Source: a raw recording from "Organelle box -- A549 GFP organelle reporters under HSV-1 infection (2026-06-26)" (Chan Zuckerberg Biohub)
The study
Live A549 human lung adenocarcinoma cells, each well carrying one GFP-tagged organelle marker, are left uninfected or given mCherry-tagged herpes simplex virus 1 (HSV-1) at MOI 3 and imaged by spinning-disk confocal every 3 hours.

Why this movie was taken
It is one of 32 infected fields (wells B3 and C3) filmed with this marker, alongside 9 uninfected fields (well A3). Nobody chose it for what it shows, and it may be uneventful. Top left: GFP-tagged SLC3A2, a plasma membrane marker, as a maximum projection that may not span the cells' whole depth. Top right: label-free phase reconstructed from brightfield, one plane. Bottom left: the virus's mCherry, which fills infected cells, one plane. Bottom right: Hoechst (DNA), one plane. There are 7 frames, at 0, 3, 6, 9, 12, 15 and 18 h after virus was added; 0.352 µm per pixel. Cells can move, divide or detach unseen between frames. Fluorescence is shown with gamma 0.7 and fixed contrast, and the brightest parts can saturate. Bleaching, drift and focus are not corrected. Fields of one well may overlap and are not independent replicates.

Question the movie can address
What, if anything, happens to the plasma membrane marker, cell shape, viral mCherry signal and DNA stain over 18 h after virus is added, and how does this compare with uninfected fields?

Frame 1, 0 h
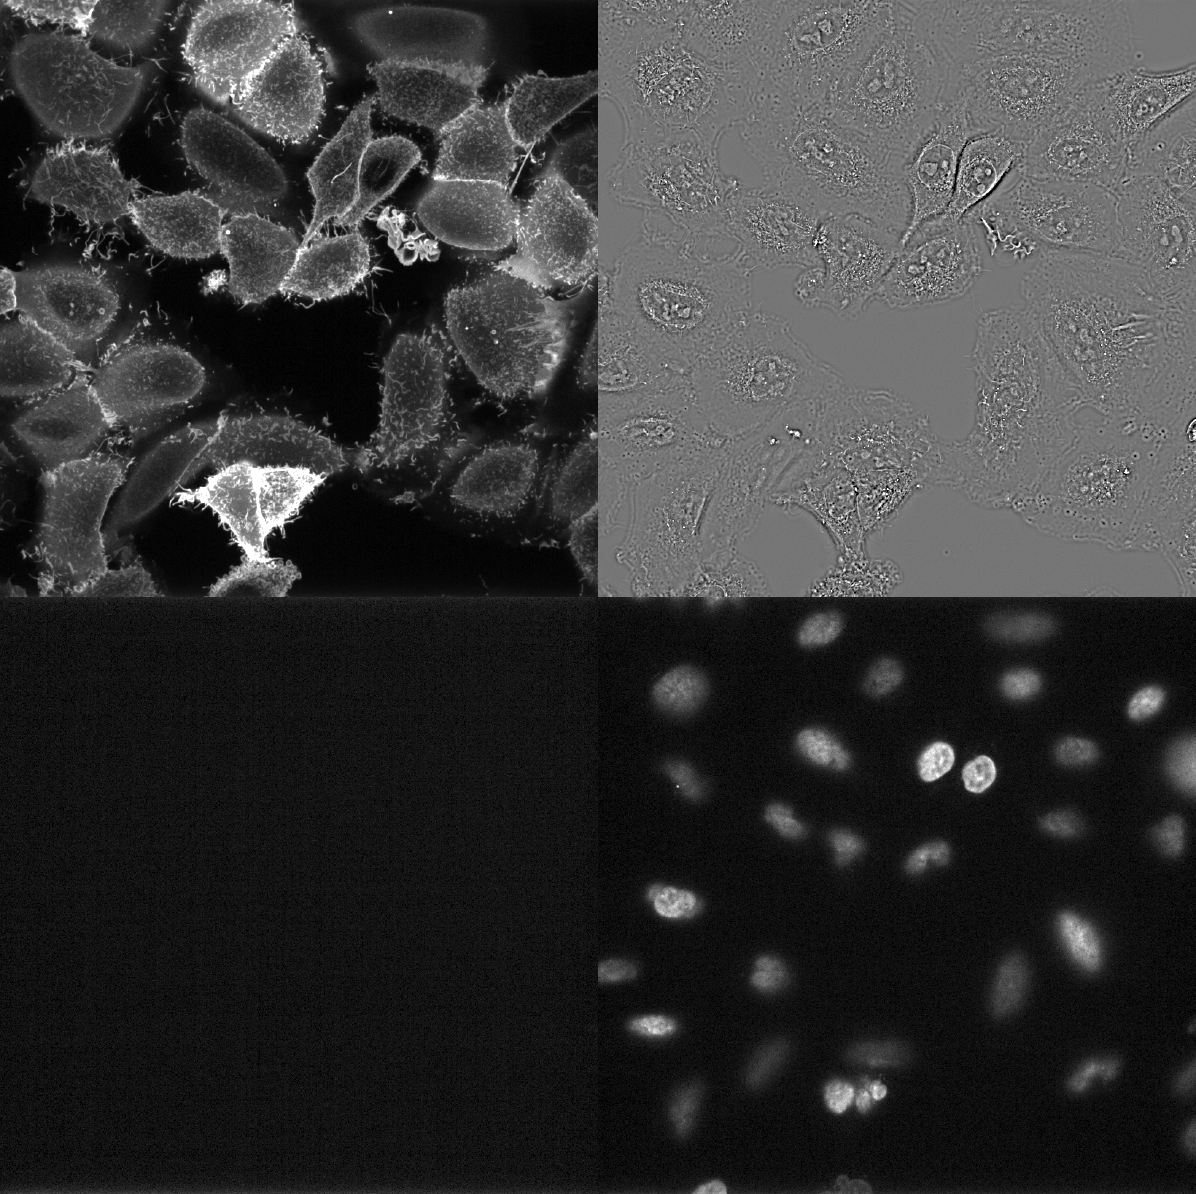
These A549 cells are lung adenocarcinoma epithelium, and the tagged SLC3A2 (CD98 heavy chain) outlines their plasma membrane. SLC3A2 normally pairs with light chains such as LAT1 to exchange amino acids, and it also associates with β1 integrins, linking nutrient supply to adhesion. The experiment asks how this surface holds up as HSV-1 takes over. In other work, the virus fuses with the cell, sends its DNA into the nucleus, shuts down host synthesis, builds replication compartments that displace chromatin, and exports virions through host membranes.

At 0 h no cell shows mCherry above background, as expected before viral genes are expressed; this cannot tell us which cells have taken up virus. The cells are flat and spread in a patchy monolayer with open gaps. SLC3A2 marks cell-cell contacts and many short, finger-like protrusions, probably microvilli and filopodia or retraction fibres. Expression varies: one adjoining pair is far brighter than its neighbours. Most nuclei are oval, with nucleoli visible in phase, but some are lobed. Within the bright pair, one cell has a single compact nucleus and the other's is split into small lobes, suggesting abnormal division or early apoptosis; without viral signal, it is probably baseline damage. Two narrow cells with bright, compact nuclei may be recent daughters.

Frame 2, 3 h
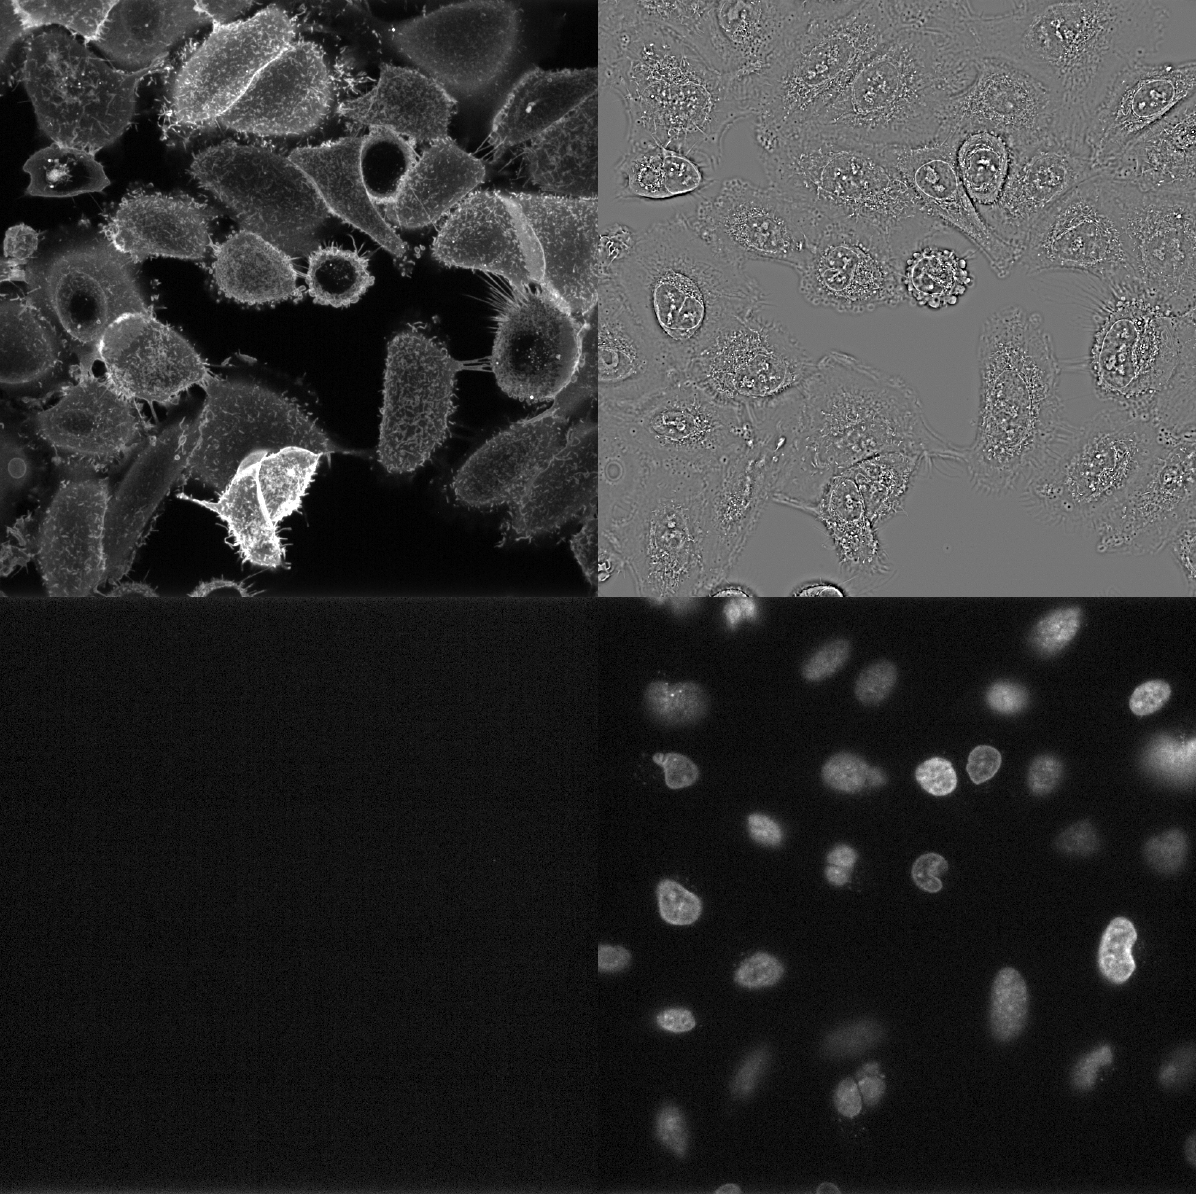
Several cells are pulling in their margins and rounding while most of the monolayer stays spread, and no cell yet shows mCherry above background. In the central row, a cell that was flat has become a small sphere covered in blebs, with a crescent-shaped nucleus. Its Hoechst is not condensed into mitotic chromosomes or apoptotic fragments, so contractile detachment or early death is likelier than division. A large cell beside the gap has also drawn in, leaving SLC3A2-positive retraction fibres anchored to its neighbours. The dark centres of these cells probably mean they are now taller than the imaged depth, not that membrane marker was lost.

HSV-1 can express immediate-early and early proteins by this time in other work, so early cytopathic rounding is possible. Two uninfected fields stay spread at 3 h apart from cells that look to be dividing or newly divided, whereas two other infected fields retract at least as much as this one. Exposure to virus is therefore a likelier cause than ordinary motility, although no reporter identifies the infected cells yet.

The bright pair remains attached and spread. An SLC3A2 boundary now separates an oval nucleus from a lobed one, and neither is more condensed, which weakens the apoptosis reading and favours abnormal division.

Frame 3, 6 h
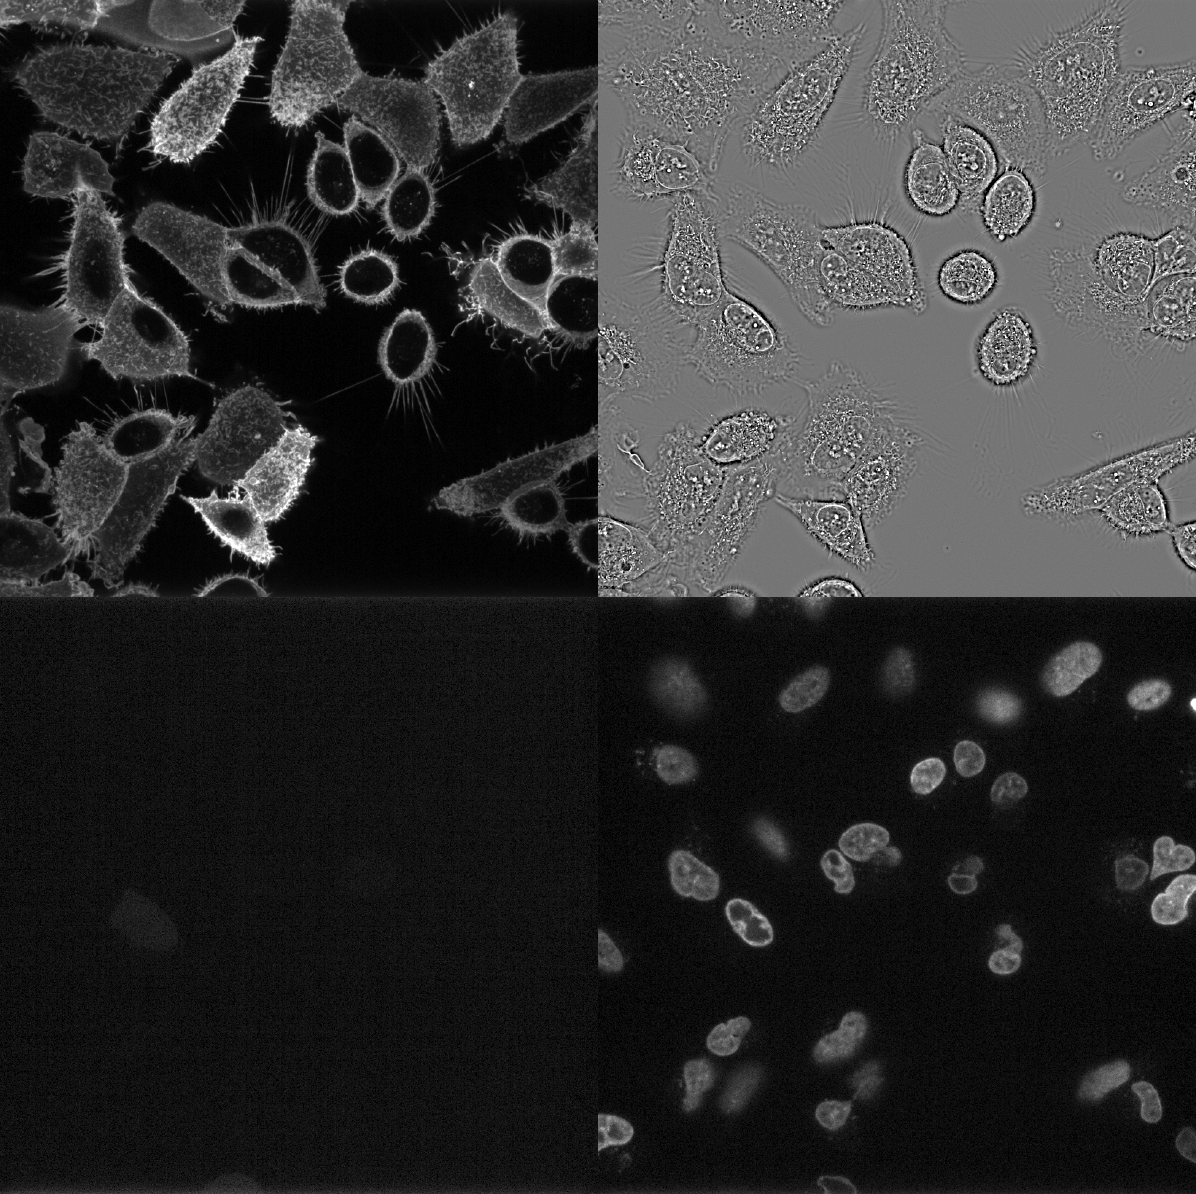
Infection now becomes detectable, as cell retraction spreads through the monolayer. A cell on the left shows faint mCherry, and its Hoechst is pushed into a rim around two large voids. The rounded cell at the lower edge is also weakly positive, with ring-like Hoechst. A third, fainter signal comes from the sphere that was blebbing at 3 h, so one of the earliest cells to round is also among the first to express the reporter. The voids fit viral replication compartments displacing chromatin, a process already under way by about 4 h in infected Vero cells (PMC6832731), though enlarged nucleoli could also make voids. Rims and voids also appear in two cells still without mCherry, so chromatin displacement can come before detectable reporter.

Many mCherry-negative cells have lost contacts and contracted too, and SLC3A2-bearing cells now cover about 54% of the field, down from 74% at 3 h. The rectangular cell beside the gap is now a compact oval, held by radiating SLC3A2-positive retraction fibres. Its body pulled in faster than its adhesions released. Uninfected fields spread further over the same interval, so early viral disruption of adhesion and actin is the likelier cause. SLC3A2 still outlines the rounded cells, so membrane remains continuous.

The blebbed sphere has smoothed without lysing, making early death less likely. The bright pair has partly separated, and its two nuclei are possibly joined by a chromatin bridge.

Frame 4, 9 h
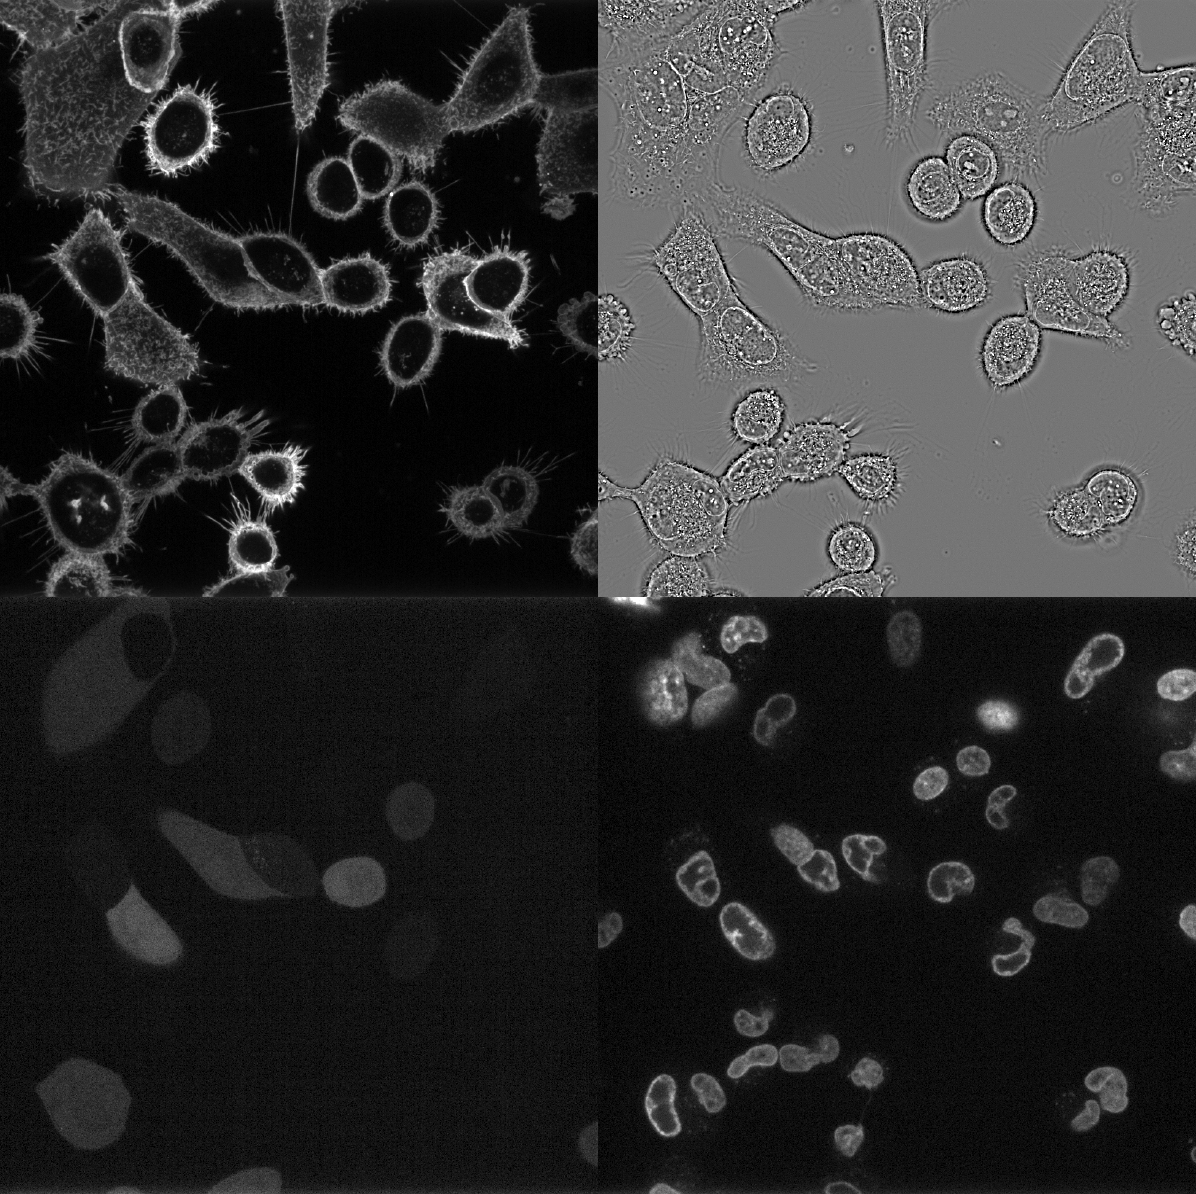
Viral expression has spread to around a dozen cells at very different levels, consistent with unequal viral dose or timing. The cell on the left that was first positive is now among the brightest, and its Hoechst voids have merged into one large space with a thin chromatin rim, strengthening the replication-compartment reading.

Some infected cells have probably fused. The elongated central cell and its neighbour have lost the SLC3A2 boundary between them, and two nuclei now share evenly filled mCherry that stops sharply at the next cell's membrane. The large upper-left cell holds about three nuclei, and a lower-left cell holds two, with clumps of SLC3A2 between them, possibly remnants of the old boundary. HSV-1 glycoproteins can drive such fusion, but unseen movement or failed division remains possible.

Rounding has also spread, including to many mCherry-negative cells such as the bright pair, so reporter level does not predict shape. A thin Hoechst thread between that pair supports a chromatin bridge.

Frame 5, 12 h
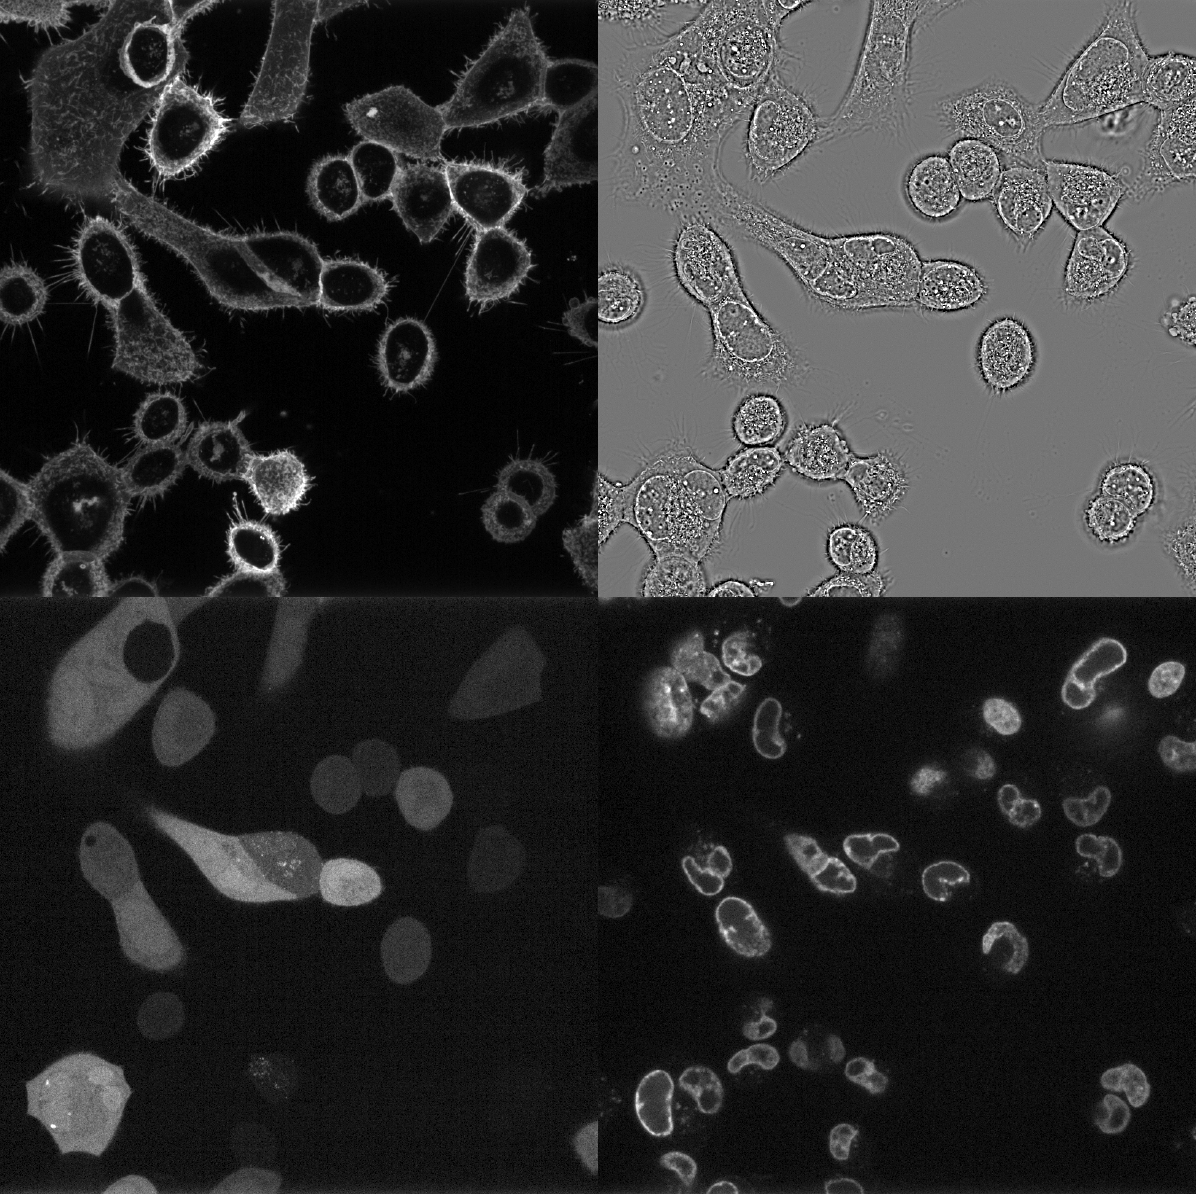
Viral gene expression is now accelerating. Most cells already positive have brightened strongly, and several have become newly visible, including the attached rounded pair; the polygonal cell at the upper right, barely detectable at 9 h, is now clear. More nuclei have thin chromatin rims around kidney-shaped voids, consistent with growing replication compartments.

The left pair differs: its lower, first-positive cell brightened by only about a third while the upper rose roughly eightfold. Leakage through a partial fusion could explain this, but the intensity step at their neck makes independent expression at least as likely. The round cell within the large infected cell's outline stays negative although mCherry-filled cytoplasm encircles it in this plane, so it is either deeply nestled or engulfed, and contact alone has not mixed cytoplasm.

SLC3A2 still lines cell surfaces, but internal clumps appear in more cells, including one nestled in a crescent nucleus's notch. This weakens the boundary-remnant reading at 9 h and favours Golgi or endosomal accumulation.

Rounding is not one-way: several cells, including the larger round one beside the multinucleate cell, have become angular or re-spread. The upper cell of the SLC3A2-bright pair has weak diffuse mCherry together with puncta, and its partner is fainter still, so this pair is probably just beginning to express the reporter. The puncta could be ingested material or reporter in endosomes or lysosomes.

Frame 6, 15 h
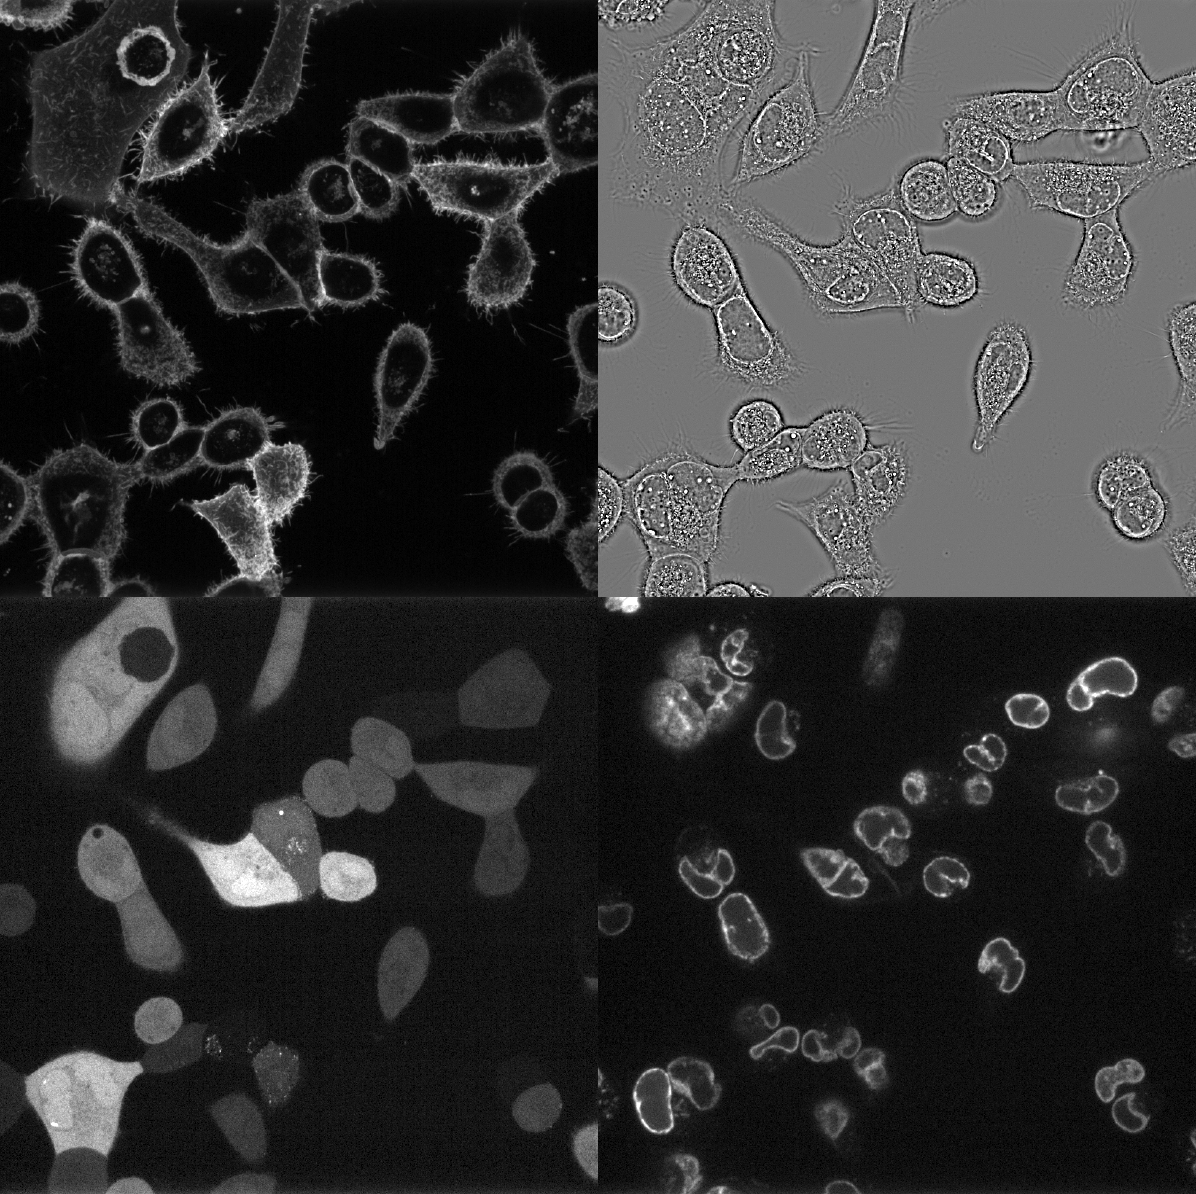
Infection is now reaching nearly every cell, and late starters are following the same course. The flat, mCherry-negative cell at the upper right has narrowed and turned faintly positive, and its evenly stained nucleus has become a chromatin rim around a void, consistent with replication compartments expanding within 3 h. The upper bright-SLC3A2 cell's weak diffuse mCherry has more than tripled, so it is clearly expressing the reporter. Its otherwise dark neighbour shows mostly puncta, yet its nucleus already has rims and voids, so it too is probably infected.

In the left pair, the upper cell has just overtaken the lower, which favours independent expression over leakage. The brightest central cell, probably fused since 9 h, holds two nuclei pressed against a shared partition. The one that stained evenly at 9 h now has a large void like its partner, as expected if both nuclei draw viral products from one cytoplasm. This cell still meets its dimmer neighbour at a sharp SLC3A2 boundary and mCherry step, so fusion has not extended to that cell.

Several infected cells have re-spread or elongated, including a lone round cell that now trails a tail. Their adhesion and cytoskeleton therefore probably still work, and SLC3A2 outlines remain continuous, without visible lysis.

